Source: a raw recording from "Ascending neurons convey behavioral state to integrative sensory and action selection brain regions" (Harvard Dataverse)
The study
The authors screen ascending neurons, which project from the fly's ventral nerve cord to the brain, by imaging their axons in tethered, behaving adult Drosophila and relating fluorescence to behavior.

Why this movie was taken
There is one representative video for each of 50 driver lines; different lines label different neurons and are not controls of each other. Here SS51021 split-Gal4 drives OpGCaMP6f (cyan, calcium) and tdTomato (red, activity-independent) in an adult female on a spherical treadmill. Top: side camera, fly facing right. Bottom: simultaneous two-photon cross-section of the neck connective, about 0.17 µm/pixel horizontally; vertical scale unknown. White outlines and magenta numbers (0, 1) are burned-in axon ROI marks and can hide signal. 300 frames at 30 frames/s, 0-9.97 s; the two-photon image updates only about 4.3 times/s. No CO2 puff is recorded. The excerpt (seconds 17-27 of a compressed 213 s composite) was picked automatically from fluorescence traces. Speckle is noise and can mask small changes; black margins are probably padding or motion correction; the fastest leg steps are barely resolved.

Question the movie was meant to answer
What does the fly do, and does fluorescence in the marked axons change in relation to its behavior?

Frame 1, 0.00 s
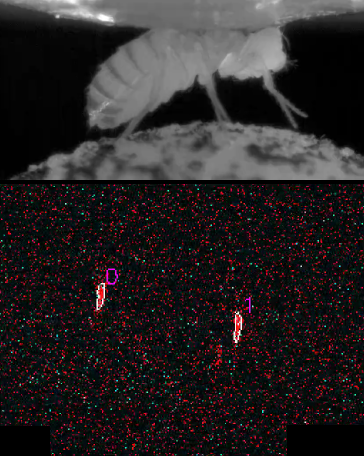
Ascending neurons carry news from the fly's ventral nerve cord, which houses the leg, wing and abdominal motor circuits, up to the brain through the narrow neck connective. Their spikes open voltage-gated calcium channels, and calcium binding makes OpGCaMP6f fluoresce over a fraction of a second to seconds, whereas tdTomato marks the same axons whatever their activity. Because the connective is cut in cross-section, each outlined profile is an axon, or possibly a tight bundle, running head-ward; the two on opposite sides are probably left and right counterparts of one cell type. The experiment asks whether their calcium follows what the tethered fly chooses to do on the ball, such as walking, resting or grooming.

At this moment the fly appears to stand, its middle and hind legs planted on the ball and its forelegs reaching forward and down, although one frame cannot separate standing from a pause between steps. Both axons hold clear tdTomato but almost no OpGCaMP6f above the scattered noise, so they are in the plane and probably near resting calcium. A fainter tdTomato patch beside axon 1 may be another weakly labelled process. Low calcium here is a baseline, not yet evidence of a link to behavior.

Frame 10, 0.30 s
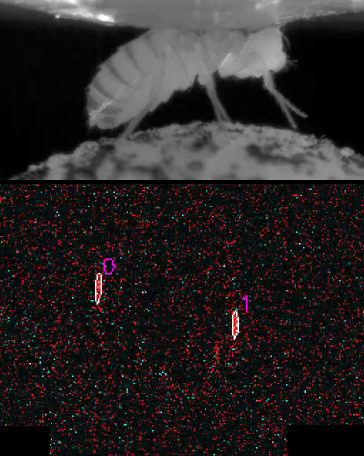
The fly is standing still. Its legs and the ball beneath it keep the same positions for 0.3 s, longer than a typical step cycle of a fly walking at moderate to high speed (roughly 0.1 s in other work), so a pause between steps is now less likely than true quiet stance. Leg motor neurons may still fire tonically to hold this posture, so stillness does not mean the nerve cord is silent.

Both axons keep their tdTomato and show no OpGCaMP6f above noise in any of the few two-photon updates, so resting, load-bearing stance does not visibly drive them, although sparse spikes could escape detection. The axons shift slightly and unequally within the connective, probably from small tissue movements or imperfect motion correction, without any matching leg movement. The faint tdTomato beside axon 1 persists and moves with it, supporting a real, weakly labelled process.

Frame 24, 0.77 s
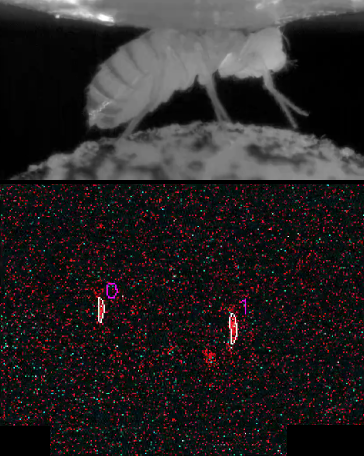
The fly keeps standing, so quiet stance now spans about three quarters of a second. Its planted legs, abdomen and the ball hold their positions, and any shift of the free foreleg tip is too small to count as a step or a grooming stroke. Leg motor circuits are probably only maintaining posture, with no stepping rhythm for an ascending neuron to report.

Both axons still show tdTomato without OpGCaMP6f above the noise in the two new two-photon updates, which extends the resting baseline without testing whether movement would recruit them. The axons again change position, axon 0 more than axon 1, and the faint process beside axon 1 becomes more compact and distinct in tdTomato. Because tdTomato does not report calcium, this probably means that the soft connective moved and a slightly different section entered the plane. Gut or hemolymph movements could do this in a motionless fly, but neither is visible here.

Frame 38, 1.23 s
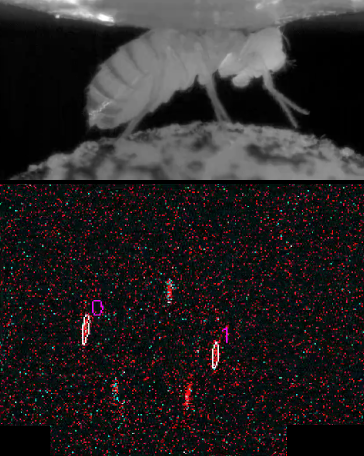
The fly breaks its quiet stance with what is probably a proboscis extension: a bulge beneath the head starts at about 0.90 s, is a rounded lobe by 1.07 s behind the planted foreleg, and is near full size at 1.23 s. The legs and ball stay still, so this is not walking. Proboscis motor neurons lie in the brain's subesophageal zone, so the nerve cord need not generate the movement. The foreleg partly hides the lobe's origin, which keeps the identification tentative.

The connective moves with it, shifting in the update at 1.00 s, when the bulge is already growing, and further by 1.23 s; both axons are carried the same way sideways, by about 2 to 3 µm. Muscle or esophageal movement probably displaces it. The process beside axon 1 becomes brighter in tdTomato, while two other profiles emerge with OpGCaMP6f, one between the axons with strong tdTomato and one near axon 0 with little. Both could have moved into the plane, although the second could also hold raised calcium. Axons 0 and 1 still show no clear OpGCaMP6f rise, so recruitment by this movement is not evident.

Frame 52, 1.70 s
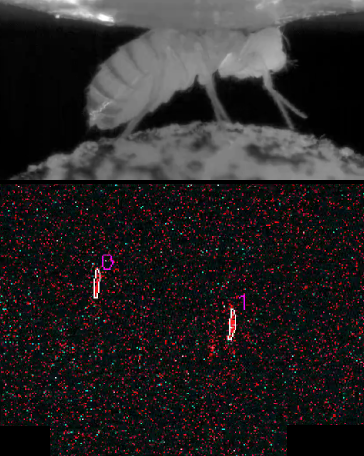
The fly withdraws its proboscis: the lobe stays out through about 1.40 s, then draws back beneath the head and is gone by 1.70 s. Extension followed by retraction within well under a second strengthens the earlier identification, since a droplet or clinging debris would not retract this way. Proboscis retractor muscles probably pull it in. The forelegs draw back slightly, but the ball and the other legs remain still, so the fly has not begun walking.

The connective shifts again by 1.47 s, during the withdrawal, consistent with mechanical coupling to proboscis or esophageal movement. The two extra profiles with OpGCaMP6f disappear in that single update. The one between the axons loses tdTomato too, so leaving the plane explains it better than falling calcium; the same probably holds for the one near axon 0. The process beside axon 1 also fades in tdTomato. Axons 0 and 1 keep tdTomato without a clear OpGCaMP6f rise, so this extension and retraction did not visibly recruit them.

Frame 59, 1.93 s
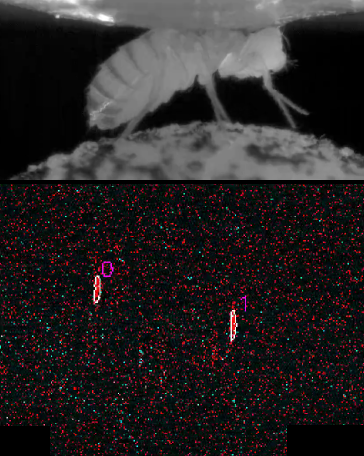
The fly is back in quiet stance after its proboscis movement. The proboscis stays in, and the middle and hind legs and the ball hold still. The forelegs ease slightly forward, roughly undoing the small draw-back during withdrawal, without a lift, step or rubbing stroke. This is probably a small postural adjustment or passive settling, and it gives no sign of a stepping rhythm.

The only new two-photon update, at 1.93 s, shows axon 0 displaced and axon 1 barely moved, so the connective is still shifting unevenly after the visible proboscis movement has ended. That weakens a strict link between the two, although slow recoil of the tissue could explain it. Axons 0 and 1 keep tdTomato with no OpGCaMP6f above noise, so no delayed calcium rise has appeared about a quarter of a second after the withdrawal. The process beside axon 1 becomes more diffuse, and a faint OpGCaMP6f cluster between the axons is too weak to separate from noise.

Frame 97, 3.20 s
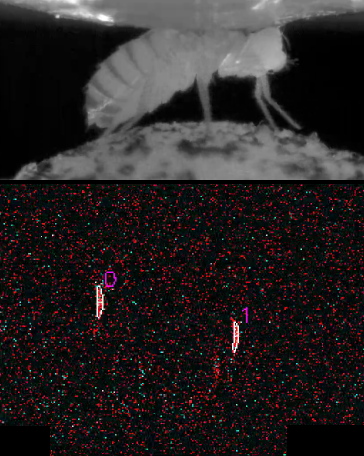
The fly switches from quiet stance to walking. It stays still through 2.57 s, then the ball starts to turn at 2.63 s and legs lift at 2.67 s. The ball's surface slides mainly rearward beneath the fly until about 3.10 s, as forward walking would drive it, probably with some turning, and then nearly stops. The nerve cord's leg circuits are therefore driving stepping that propels the ball, in a bout of roughly half a second rather than a continuous run.

Axons 0 and 1 keep steady tdTomato. Their OpGCaMP6f edges up in the 2.87 and 3.10 s updates, but a similar value appears once in axon 0 just before stepping, so the increase is at the limit of detection. This bout gives at most weak recruitment, though a slow calcium rise may be starting.

The connective shifts before stepping and again during it, with axon 0 tilting at 2.87 s. A small OpGCaMP6f cluster appears close beside axon 0 in the update at 2.17 s, weakens in the next and is gone by 2.63 s, with no proboscis extension visible. It lies at a different place from the profiles seen during the proboscis extension; a process crossing the plane is the simplest explanation.

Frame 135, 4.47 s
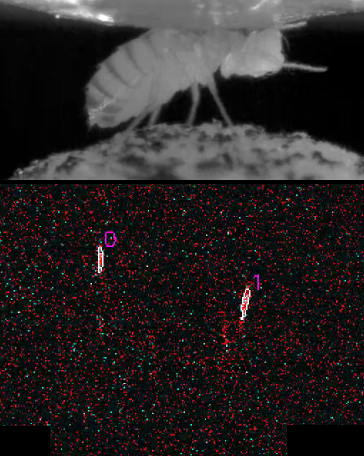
The fly walks again in a second bout, then frees its forelegs for what is probably head grooming. From 3.37 to about 3.77 s the ball reverses and its surface runs toward the fly's head, faster on the side nearer the camera than at the top. That pattern fits a strong turn, perhaps with some backward walking; one side view cannot separate them. One foreleg reaches the head at 3.80 s, both dip low in front of the body from 3.87 s, and from 4.10 s both are raised to head height while the middle and hind legs take over support. Foreleg circuits in the front of the nerve cord are therefore probably uncoupled from the walking rhythm.

OpGCaMP6f now rises in both axons while tdTomato stays level: axon 1 brightens at 3.80 s and both stand clearly above stance in the 4.03 and 4.27 s updates. The pair is therefore recruited around the change from walking to foreleg movement. The indicator's lag leaves open whether the late turn or the foreleg lift starts it.

Both axons also shift the same way as the forelegs rise, probably because head or neck movement displaces the connective. A faint OpGCaMP6f streak near axon 1 at 3.57 s does not persist.

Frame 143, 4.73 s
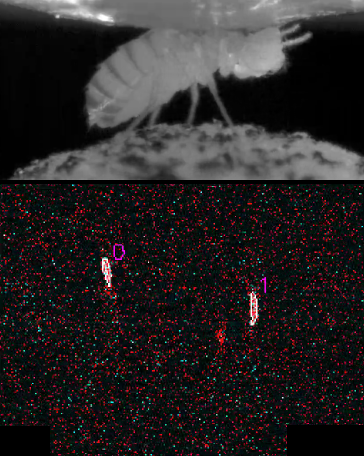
The fly is now grooming its head with its forelegs. They swing repeatedly between the head and the space in front of it, moving apart at 4.63 s, both reaching forward at 4.70 s and both raised beside the upper face by 4.73 s. These reversals make the single reach left open earlier unlikely. Foreleg circuits at the front of the nerve cord are probably producing the strokes while the middle and hind legs hold a steady stance on a nearly still ball. Positions change greatly within one video frame, so the stroke rate and the exact target, eye or antenna, stay uncertain.

OpGCaMP6f stays high in both axons at 4.50 s and climbs further at 4.73 s, to roughly twice the level of quiet stance, while tdTomato is unchanged. Calcium is therefore raised on both sides as the first strokes are made, which suits neurons that report foreleg or grooming activity to the brain. Axon 0 moves and tilts first one way, then the other, while the process beside axon 1 becomes compact and brighter in tdTomato; the head also tips slightly by 4.73 s, so grooming probably pulls on the connective.

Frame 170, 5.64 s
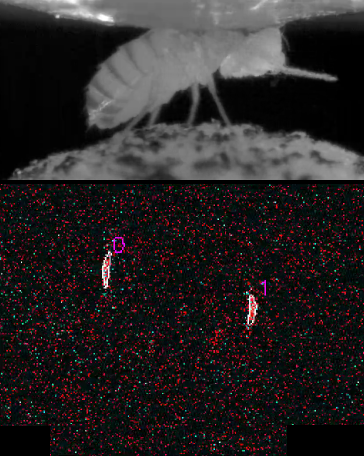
The fly keeps grooming its head. One foreleg points forward and level at 5.04 and 5.20 s, reaches downward at 5.34 s, is back beside the upper face at 5.47 s and reaches down again at 5.64 s, while the middle and hind legs hold their stance on a nearly still ball. The head changes its angle with the strokes, probably because neck muscles turn it to present different surfaces to the legs. In other work, flies nod the head during dorsal head grooming, and such nodding helps the legs reach (PMC11026096).

OpGCaMP6f stays raised in both axons through this second of strokes, well above stance in every update, with axon 0 the brighter of the two. In the 5.20 s update axon 0 is back near its resting place in the connective and is still bright, and tdTomato does not rise, so calcium rather than a changed section best explains the signal. The connective also moves reversibly: by 5.20 s the axons lie closer together and by 5.43 s they have separated again, which strengthens the idea that head movement pulls on them. The process beside axon 1 thins and then becomes diffuse, probably as the section through it changes.

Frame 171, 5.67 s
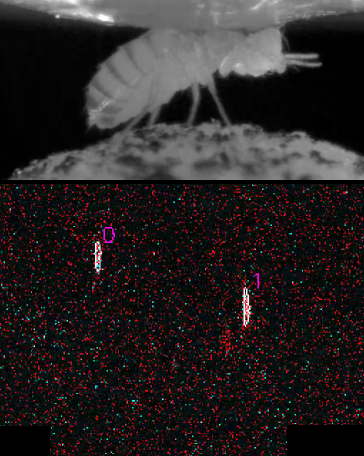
The fly continues its grooming sequence, and within one video frame its forelegs go from a single leg visible, pointing forward and slightly down, to two held parallel and close together in front of the face. Foreleg circuits are probably bringing the legs into phase, either for a joint head stroke or to rub them clean against each other, but one frame cannot tell these apart. The head's lower outline also changes, suggesting that it rotates with the legs, while the middle and hind legs stay planted.

Both axons are displaced in the same direction, axon 0 more, which fits the connective being pulled by the head, although the two-photon update may include movement from the neighbouring quarter second. OpGCaMP6f remains high in axon 0 and axon 1 alike, at about twice the stance level. Calcium has therefore stayed up through about a second and a half of foreleg grooming, as continued firing would maintain it.

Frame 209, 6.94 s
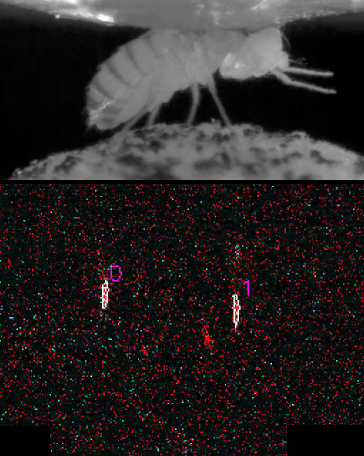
The fly is still grooming, and its forelegs now work mostly in front of the face: they are held together at 5.67 and 5.87 s, spread by 6.10 s and widely apart at 6.30 s, then parallel again at 6.50 and 6.74 s. In other work, flies alternate in-phase head sweeps with out-of-phase rubbing of the forelegs that scrapes off debris (PMC8694699). This sequence fits that pattern, but the rub itself is not resolved. The head rotates too, while the middle and hind legs hold a steady stance.

Both axons keep high OpGCaMP6f throughout. Axon 0 peaks at 5.90 s, when its OpGCaMP6f nearly matches its tdTomato, and stays bright to 6.83 s; axon 1 holds a steadier plateau. TdTomato changes little, so the signal reports calcium that is raised on both sides for as long as the forelegs groom, with fluctuations too noisy to match to single strokes. The axons are well separated at 6.37 s and closer at 6.83 s, and remain bright in both poses. A faint OpGCaMP6f cluster above axon 1 in the 6.83 s update lies outside its outline and appears in only one update.

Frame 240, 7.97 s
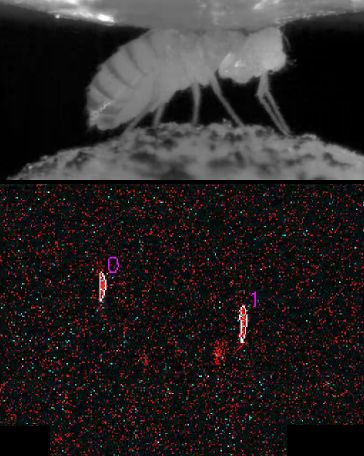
The fly ends its grooming bout and returns its forelegs to support. The last parallel pose in front of the face is at about 7.03 s; the forelegs then dip toward the ball at 7.07 and 7.17 s, lift again, and settle on it by about 7.53 s. The ball turns slightly at 7.17 to 7.20 s and the planted middle legs shift with it, so the legs are probably redistributing load into stance rather than starting to walk. From about 7.90 s a bulge grows beneath the head, and at 7.97 s it is already well over half the size of a small lobe, probably an early proboscis extension.

OpGCaMP6f falls as grooming stops: it is still raised in axon 0 at 7.07 s, declines in step with the forelegs coming down, and is near the stance level in both axons by 7.77 s. TdTomato stays level, so this is probably calcium being cleared after firing drops, with the indicator's own decay adding a delay. The fall with the end of the behavior ties the raised calcium to grooming more firmly than its onset did. The axons also move apart, as if the tissue relaxed when head and forelegs changed position.

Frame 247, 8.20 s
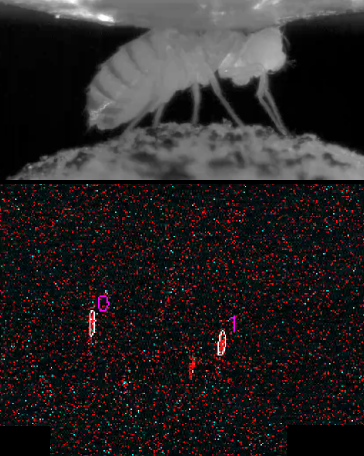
The fly makes what is probably a second proboscis extension from quiet stance. The bulge beneath the head is a distinct rounded lobe by 8.00 s, reaches nearly full size by 8.17 s and is still out at 8.20 s, behind the forelegs, much as in the first episode. Proboscis motor neurons in the brain are probably driving it, while the legs stay planted and the ball stays still. The foreleg tips ease back only slightly, without a step.

The connective shifts in the single new two-photon update, at 8.00 s. Both axons are carried the same way sideways, by about 2 to 4 µm, and come closer together, and the process beside axon 1 becomes more compact and brighter in tdTomato. The same sideways displacement and brightening accompanied the first extension and no other behavior so far, which supports mechanical coupling to the proboscis or esophagus. Axons 0 and 1 keep tdTomato, and their OpGCaMP6f is down near the stance level after grooming, with no new rise. This update covers only the start of the extension, so a later response is still untested.

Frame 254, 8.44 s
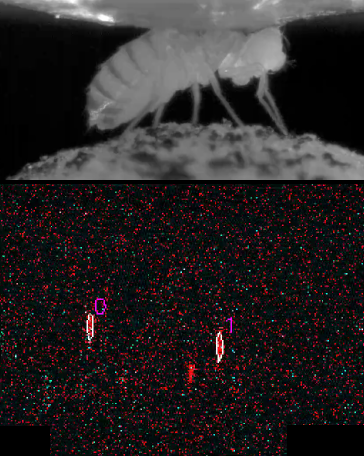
The fly holds its proboscis out while standing still. The lobe beneath the head keeps its extended shape throughout, so proboscis motor neurons are probably sustaining the extension, although a passive hold is possible. The legs and ball stay in place, giving no sign that leg circuits have begun a stepping rhythm.

The connective moves again in the single new two-photon update, at 8.24 s. Both axons shift together by about the same small amount and keep their spacing, which looks more like displacement of the whole tissue than the earlier uneven shifts. Axon 1 and its neighbouring process show somewhat stronger tdTomato, probably because the section through them changed.

Axon 0 has a few OpGCaMP6f pixels at one end, no stronger than earlier flicker, and axon 1 shows no rise. This update was probably scanned partly while the proboscis was emerging, so it argues against a strong, immediate response but leaves a slower one open.

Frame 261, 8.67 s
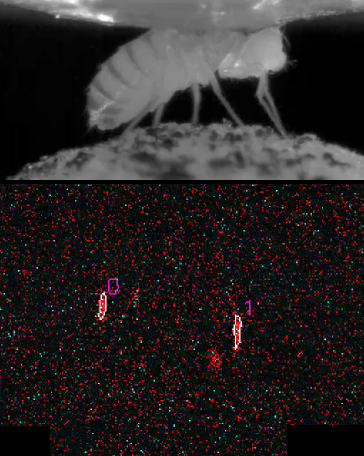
The fly retracts its proboscis, ending the second extension. The lobe starts to shrink at about 8.47 s and is gone by 8.60 s, probably pulled in by retractor muscles under the brain's proboscis motor neurons. It was distinct for a little over half a second, similar to the first episode, so these look like two brief, complete extension-retraction cycles. The legs and ball stay still, so the nerve cord's walking circuits remain disengaged.

The connective shifts back in the one new two-photon update, at 8.47 s, as retraction begins. Both axons return toward their places before the extension and move slightly apart, as after the first one, while the process beside axon 1 becomes more diffuse in tdTomato. A faint OpGCaMP6f streak with some tdTomato appears close beside axon 0, at the same site as the cluster seen before walking and not where the first extension exposed its profiles; tissue displacement probably brings a neighbouring process into the plane. Axons 0 and 1 keep tdTomato with OpGCaMP6f near the stance level, so about half a second of extension does not visibly recruit them; any response to retraction is still untested.

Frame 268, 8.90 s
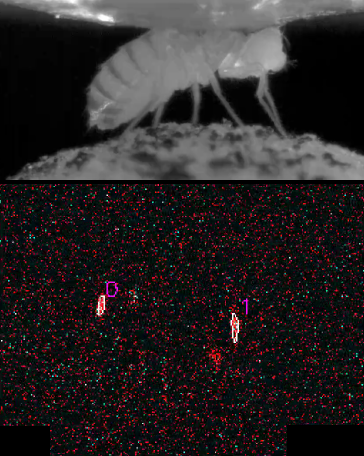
The fly is back in quiet stance after its second proboscis extension. The proboscis stays tucked beneath the head, and the legs and ball hold still. As after the first extension, no step or foreleg stroke follows at once, so the leg circuits are probably only maintaining posture.

The one new two-photon update, at 8.70 s, comes at or just after the end of the retraction. Both axons keep tdTomato, and their OpGCaMP6f is slightly above the stance average but far below its level during grooming and close to the scatter seen at rest, so retraction brings no strong recruitment; a slower rise remains possible. Axon 1 shifts slightly while axon 0 stays nearly in place with a shorter profile, consistent with small tissue recoil changing the section. The process beside axon 1 becomes more compact in tdTomato.

The faint OpGCaMP6f cluster close beside axon 0 persists with a little tdTomato. It lies at the same offset from axon 0 as the cluster seen before walking, which favours a real neighbouring process over noise, and its visibility does not follow proboscis position.

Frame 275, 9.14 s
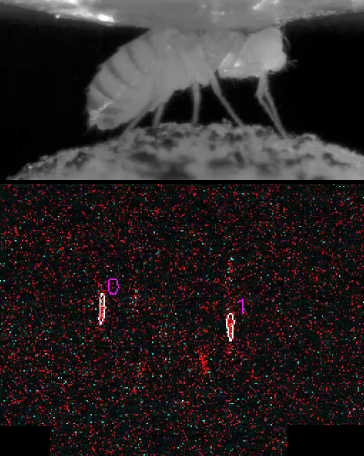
The fly remains in quiet stance, with its legs, ball and tucked proboscis holding still, so no new motor program has visibly started since the second proboscis extension.

The one new two-photon update, at 8.94 s, comes about a third of a second after the proboscis was withdrawn. Axons 0 and 1 keep strong tdTomato with no OpGCaMP6f above noise, which makes a delayed response to retraction less likely, although a weak or slower one could still be missed.

The connective has not settled. Axon 0 regains a longer profile, while axon 1 and its neighbouring process move slightly toward axon 0 and that process stretches out. Slow recoil or internal movement of gut or hemolymph could cause this in a motionless fly. The OpGCaMP6f cluster near axon 0 thins into a faint streak, and another weak cluster, with some tdTomato, appears above axon 1, roughly where one appeared at 6.94 s. Its return hints at a real, weakly labelled process sliding into the plane rather than pure noise.

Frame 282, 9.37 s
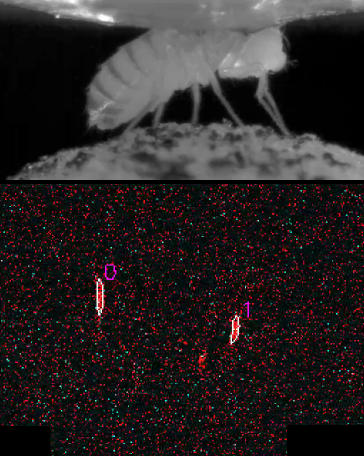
The fly stays in quiet stance, with its proboscis tucked and its legs and ball essentially still, so leg circuits are probably still only holding posture. A slight forward drift of the foreleg tips is too small to call a step.

The one new two-photon update, at 9.17 s, comes more than half a second after the proboscis was withdrawn. Axons 0 and 1 keep strong tdTomato with no OpGCaMP6f above noise, which further weakens the case for a slow response to retraction.

The connective shifts again without visible behavior: the axons move apart, axon 0 is displaced more and has a longer profile, and axon 1 tilts. The weak OpGCaMP6f streak near axon 0 and the cluster above axon 1 both disappear in this same update. Their joint loss with tissue movement fits processes leaving the plane better than two independent calcium falls, although noise remains possible. The process beside axon 1 becomes compact and brighter in tdTomato, so this change does not require proboscis extension.

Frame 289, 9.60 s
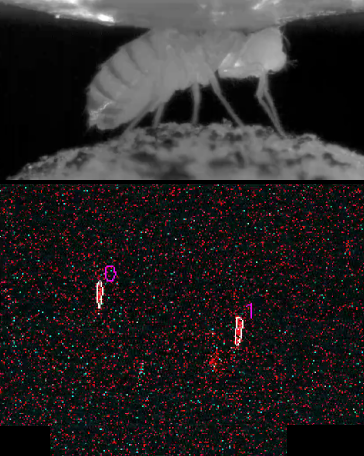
The fly stays in quiet stance, with its proboscis tucked and its planted legs and ball still. The foreleg tips ease back about as little as they drifted forward before, which suggests passive settling or a minor postural correction rather than the start of stepping.

The one new two-photon update, at 9.40 s, comes about 0.8 s after the proboscis was withdrawn. Axons 0 and 1 keep strong tdTomato with OpGCaMP6f near the stance level, so a delayed response to the second extension looks increasingly unlikely, although weak activity could still be missed.

The connective deforms again without visible behavior: axon 0 has a shorter profile, axon 1 straightens, and its neighbouring process moves closer to it while becoming more diffuse in tdTomato. In the same update a faint OpGCaMP6f cluster appears between that process and axon 0. It is not the one that came and went close beside axon 0 around the second extension, but lies nearer the site of a profile seen during the first. Its strength is close to the noise, so a process sliding into the plane, a small calcium rise and noise all remain possible.

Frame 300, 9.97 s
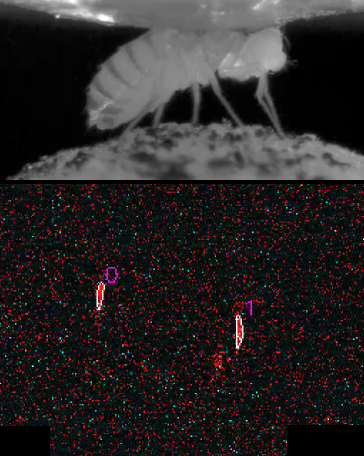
The fly ends the excerpt in quiet stance, its planted legs and the ball still. The head's underside looks slightly fuller at 9.97 s, much as it did at the very start of the second proboscis extension, but no lobe emerges, so a third extension cannot be called.

The two new two-photon updates show the axons in a moving connective: axon 0 shortens and then lengthens, axon 1 also lengthens, and the process beside axon 1 becomes compact and brighter in tdTomato. The faint OpGCaMP6f cluster between that process and axon 0 disappears in the first update. Axons 0 and 1 keep tdTomato, with OpGCaMP6f back near the level of the opening stance.

The pair therefore held low calcium in stance and during two proboscis extensions, at most slightly more in the walking bouts, and about twice as much signal throughout foreleg grooming, falling again when grooming stopped. These axons probably tell the brain about grooming or foreleg activity, although one bout cannot separate that from a slow response to the walking and turning that came first.

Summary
Ascending neurons carry signals from the ventral nerve cord's motor circuits through the neck to the brain. OpGCaMP6f reports calcium entering their axons during spiking, while tdTomato marks the axons regardless of activity. The fly stood quietly at first, then probably extended its proboscis from about 0.9 s and had withdrawn it by 1.63 s. It walked in two short bouts: from 2.63 to 3.10 s the ball ran mainly rearward, as in forward walking, and from 3.37 to about 3.77 s it reversed, probably in a strong turn. Head grooming with the forelegs followed from about 4.1 to 7.0 s while the middle and hind legs gave support, and the forelegs settled on the ball by about 7.53 s. A second probable proboscis extension was distinct from 8.00 s and gone by 8.60 s, and quiet stance followed to 9.97 s. OpGCaMP6f was low in both axons in stance, edged up around walking, was clearly raised from about 4.0 s through grooming, and fell back by about 7.8 s. TdTomato stayed level throughout.

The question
The movie answers it for this one bout: fluorescence in both marked axons changes with behavior, most clearly with foreleg grooming. The share of the axon interiors bright in OpGCaMP6f goes from about one sixth in the opening stance to about half during grooming (4.03 to 6.83 s), and returns to about one fifth after 8 s. The rise is bilateral, persists when the axons lie near their resting positions (5.20 s), and comes without a tdTomato change, so it is calcium rather than tissue movement. Walking brings at most a weak rise, and neither proboscis extension brings a clear one. Because walking and turning came just before grooming and the indicator is slow, grooming, foreleg movement in general and a delayed response to the turn cannot be fully separated. Outlines, noise, compressed display and slow updates still hide small responses.

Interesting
First, both axons are carried sideways by about 2 to 4 µm during both proboscis extensions (1.00 to 1.23 and 8.00 to 8.23 s) and return as the proboscis goes in; no other update reaches those positions. The proboscis or esophagus probably pulls on the connective; confidence is moderate to good with two events. Other shifts occur during grooming and in quiet stance (9.37 s). Imaging during induced extensions, with the esophagus cut or left intact, would test it.

Second, axon 0 peaks higher than axon 1 (5.90 s), though both stay raised. The pair may report the left and right forelegs unequally, or the section may differ; confidence is low. Tracking each foreleg from several cameras against each axon over many bouts would test it. Faint OpGCaMP6f profiles also come and go at several separate sites near the axons (1.23, 2.17, 8.47 s), probably other processes sliding through the plane.

Third, both proboscis extensions occur in quiet stance, with no visible food, and each is out for about half a second. They may be spontaneous movements belonging to rest; two events make this a guess. Scoring extensions against locomotion over long recordings, while silencing proboscis motor neurons to confirm the movement, would test it.

